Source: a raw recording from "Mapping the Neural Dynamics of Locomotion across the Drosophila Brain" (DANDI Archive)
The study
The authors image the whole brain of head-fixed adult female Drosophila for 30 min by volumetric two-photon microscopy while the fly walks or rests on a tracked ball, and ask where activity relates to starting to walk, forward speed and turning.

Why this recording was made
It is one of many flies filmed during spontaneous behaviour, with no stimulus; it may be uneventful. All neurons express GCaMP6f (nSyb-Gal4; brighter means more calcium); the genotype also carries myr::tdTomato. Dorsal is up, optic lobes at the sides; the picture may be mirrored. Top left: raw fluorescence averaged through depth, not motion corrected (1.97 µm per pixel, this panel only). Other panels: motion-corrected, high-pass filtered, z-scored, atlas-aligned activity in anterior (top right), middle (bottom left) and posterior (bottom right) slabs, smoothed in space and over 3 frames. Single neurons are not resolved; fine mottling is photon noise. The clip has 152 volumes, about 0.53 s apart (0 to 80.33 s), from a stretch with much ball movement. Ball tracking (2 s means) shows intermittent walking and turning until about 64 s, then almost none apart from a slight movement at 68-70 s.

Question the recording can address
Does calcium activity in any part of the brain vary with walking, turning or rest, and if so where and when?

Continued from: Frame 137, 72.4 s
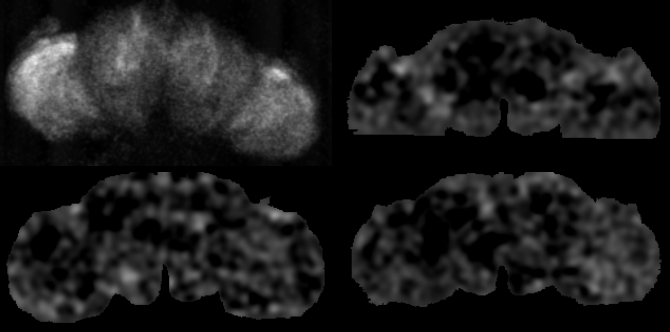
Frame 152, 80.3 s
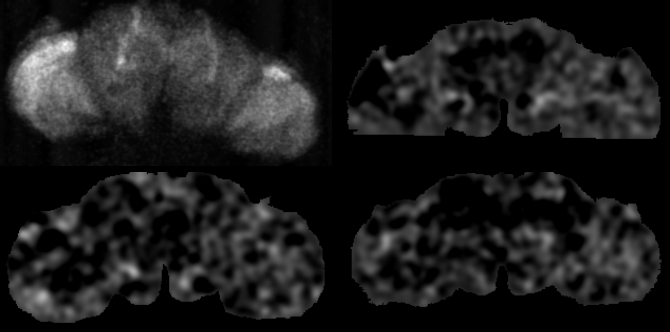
The central brain stays in its low state to the end, about 16 s after sustained walking stopped, with no broad rise like those during walking. Calcium falls furthest in the posterior dorsal neuropils of both hemispheres near 76.6 s, then recovers only partly, and the anterior dorsal midline stays low. This persistence strengthens the link between widespread activity and locomotion, though with one long rest a resting posture or slow drift could still deepen it.

Some neuropils remain active at rest. The ventral focus on the less active side, perhaps gnathal, peaks near 73 s and is gone by 74 s. Both posterior optic lobes rise slightly from a low at 76.6 s toward 79.3 s. By 80.3 s ventral foci flank the oesophagus again, beneath anterior strips bordering dark pockets. The brain also jumps vertically by up to about 3 µm in this stretch, more than during walking, although the ball is still. Such movement, perhaps from the proboscis or posture, may contribute to these edges.

The lobe that held the optic-lobe patch stays low in its anterior and middle slabs, most clearly at 76-79 s, while its partner stays near average. This favours a walking-linked, perhaps visual, source. Turning signals remain unproven.

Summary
Neurons across the fly's central brain shared repeated rises and falls in calcium that followed the fly's walking bouts, then stayed low once walking stopped. In this circuit, the optic lobes supply vision, the central neuropils combine it with internal state, descending neurons drive the leg circuits and ascending neurons report movement back. GCaMP6f shows the summed calcium of these populations.

From 0 to 64 s, the central brain rose for a few seconds at a time, notably around 4.8, 9.0, 14.4-15.4, 21.3, 28.7, 42.0, 50.5 and 56.9 s, each with ball movement. The pauses at 2-4, 6-8, 10-12, 18-20, 26-28 and 46-48 s brought troughs, and the stop at 58-60 s broke up the preceding peak. Recruitment spanned depth but varied in pattern: one hemisphere often led, sometimes reversing, and sites beside the oesophagus could outlast the broad fall (23.4 s). One optic lobe held a lateral patch, lit briefly at about 15 and 22 s and sustained from about 29 s; it rose and fell with the centre on a raised level of its own. After 64 s, the central brain sank and stayed low to 80.3 s, with only local activity, including ventral foci and slight posterior optic-lobe rises.

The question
Yes for walking versus rest. Mean central activity, in 2 s steps, correlates with turning speed (r = 0.75 over the clip; at most 0.33 when the traces are shifted against each other), and anterior, middle and posterior slabs each do so within 0-64 s (r = 0.60-0.71). Four other flies filmed the same way give 0.62-0.84. Brief pauses lower the centre, and the rest at 66-80 s lowers it further, for far longer than GCaMP6f decay explains. The raw, unregistered fluorescence follows the same course. The optic lobe with the patch also follows movement, its partner only weakly.

Forward and turning speed rise together (r = 0.60), so they are hard to separate; at 24-26 s the fly turned without walking forward and the centre stayed low. Signals for left versus right turns cannot be tested, because the record has no turn direction. The hemispheric imbalance does not grow with turning speed and was large in still periods (2-4, 18-20, 58-60 s). With 2 s means, I cannot say whether calcium leads or follows movement. Depth shifts and posture remain possible contributors.

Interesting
1. The optic-lobe patch stayed raised for over 10 s, carried the same fast rises as the centre, and was gone about 3 s after walking ended. A similar lateral site is prominent in one or both optic lobes of other flies in this set. Medulla neurons may respond to self-generated visual motion or receive a walking-state signal; in other work visual projection neurons are modulated by both visual and motor signals of self-movement (PMC9651947). I am fairly confident that it is walking-linked, and unsure of the cause. Imaging in darkness while tracking the ball, with tdTomato as a motion control, would separate these.

2. A focus beside the oesophagus, mostly stronger on one side, sometimes outlasted the broad rises, including while the ball turned without forward movement (25.0 s). It could be steering activity in the lateral accessory lobe, or an antennal-lobe signal. Confidence is low, because dark pockets there suggest displacement. Aligning it to signed turn velocity and imaging identified cell types would test this.

3. Ventral foci, perhaps gnathal, stayed active into rest (64-73 s, 80.3 s) while dorsal neuropils were low, and the brain jumped vertically by up to about 3 µm late in the rest, more than during walking. Feeding or grooming circuits may remain engaged, or proboscis movement may shift the brain. Confidence is low; filming the proboscis and legs, with tdTomato imaging, would help decide.

